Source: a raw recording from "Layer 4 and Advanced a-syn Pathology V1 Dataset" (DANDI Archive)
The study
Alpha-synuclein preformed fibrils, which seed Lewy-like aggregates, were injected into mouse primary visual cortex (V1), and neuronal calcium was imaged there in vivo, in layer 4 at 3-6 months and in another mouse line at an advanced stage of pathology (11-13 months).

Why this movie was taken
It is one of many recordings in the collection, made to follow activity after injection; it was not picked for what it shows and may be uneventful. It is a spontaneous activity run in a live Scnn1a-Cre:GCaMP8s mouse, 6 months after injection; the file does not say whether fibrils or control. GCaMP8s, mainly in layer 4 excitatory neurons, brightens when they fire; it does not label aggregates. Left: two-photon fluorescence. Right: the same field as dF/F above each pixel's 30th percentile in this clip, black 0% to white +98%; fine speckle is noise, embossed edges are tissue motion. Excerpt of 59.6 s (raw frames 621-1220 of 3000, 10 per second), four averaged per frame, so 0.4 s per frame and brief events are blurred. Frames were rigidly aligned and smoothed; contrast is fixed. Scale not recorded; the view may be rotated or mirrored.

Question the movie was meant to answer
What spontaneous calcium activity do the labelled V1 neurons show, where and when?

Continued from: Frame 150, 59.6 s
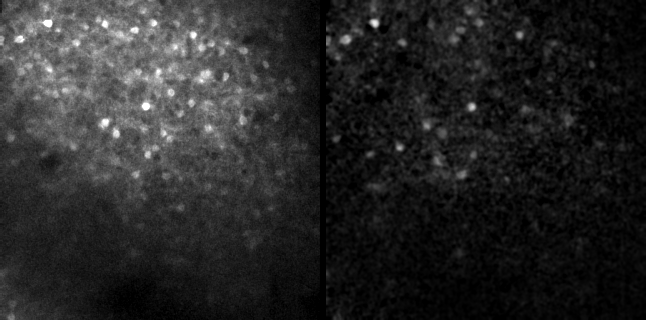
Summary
Layer 4 excitatory neurons in V1 combine thalamic input with recurrent excitation and inhibition. When they spike, calcium enters and GCaMP8s brightens; when spiking slows, calcium is cleared and the signal falls. For 59.6 s, small, changing subsets fired while most resolvable somata stayed near baseline. About a dozen somata were active at 0.0 s. Three separated neurons dominated at 10.4 s, then declined on different schedules. Scattered recruitment at 16.4 s gave way to a local cluster and repeated central bursts by 21.6 s, then to another central neuron from 22.8 s. Corner and upper-edge cells came on one after another at 35.2–36.4 s, a side-edge pair overlapped from 43.6 s, and a corner neuron saturated the display by 55.6 s. Responses ranged from brief flares to several seconds of probable continued firing. The whole field repeatedly dimmed by about 5–15% within a second or so, for example at 14.4 s, in inactive somata, neuropil and the dark territory alike, so these drops do not mark population silence. No population-wide burst appeared: at most 19 of 111 responding cells were above 25% dF/F at once, no more than in time-shuffled traces.

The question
The movie answers this largely for the resolvable cells. Labelled neurons showed sparse, asynchronous spontaneous activity, mostly in the densely labelled region, with changing leaders and occasional local co-activation. The frames at 0.0, 24.8, 50.0 and 59.6 s show different but overlapping active sets; 36.0 s shows the clearest local group. The sparsely labelled territory also responded, with several somata between 16 and 24 s and a far-corner soma from about 43 to 51 s. The same count did detect a shared event in a recording from another mouse of this collection. Spike counts, exact onset order and fine synchrony remain unresolved because of 0.4 s averaging, display saturation, field-wide brightness changes and motion. Neuropil activity is uncertain. With treatment unstated, aggregates unlabelled and no known control, nothing here can be attributed to alpha-synuclein. In other work, fibril seeding from the striatum raised spontaneous activity and synchrony in layer 2/3 of somatosensory cortex after 9 months (PMC8643497), which shows what to test for.

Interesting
First, some neurons return as leaders. A soma at the same central position is strong at 24.8 and 50.0 s and active at 59.6 s; a side-edge soma is strong at 10–13 s and again at 42–50 s. They may be especially excitable or strongly driven. I am confident of recurrence, but not of cause. Tracking cells across all 3000 frames and days would test stability.

Second, close neighbours sometimes take turns, as at 24.8–28.4 and 51.2–52.4 s, but this is not a rule. The 12 closest pairs, about one soma diameter apart, were slightly anticorrelated (mean −0.12, just outside shuffled traces), the next closest 23 pairs were positively correlated (+0.15), and another run from this mouse showed no such anticorrelation. Chance or overlap of adjacent cells could explain the examples.

Third, the whole field dims and recovers, most deeply at 9.6, 14.4–15.2, 30.8, 39.2 and 53.2 s. Resting somata keep their pattern at most of these moments, so a plane shift is not well supported, although sideways motion is clear at 36.4–38.4 s. Blood-vessel occlusion changes GFP brightness in V1 by about 1% on average at running onset (PMC12119086), much less than here. The other recordings opened show similar fluctuations, so it is not peculiar to this run. The cause is unknown; a calcium-independent marker with locomotion, pupil and laser-power records could separate the candidates.

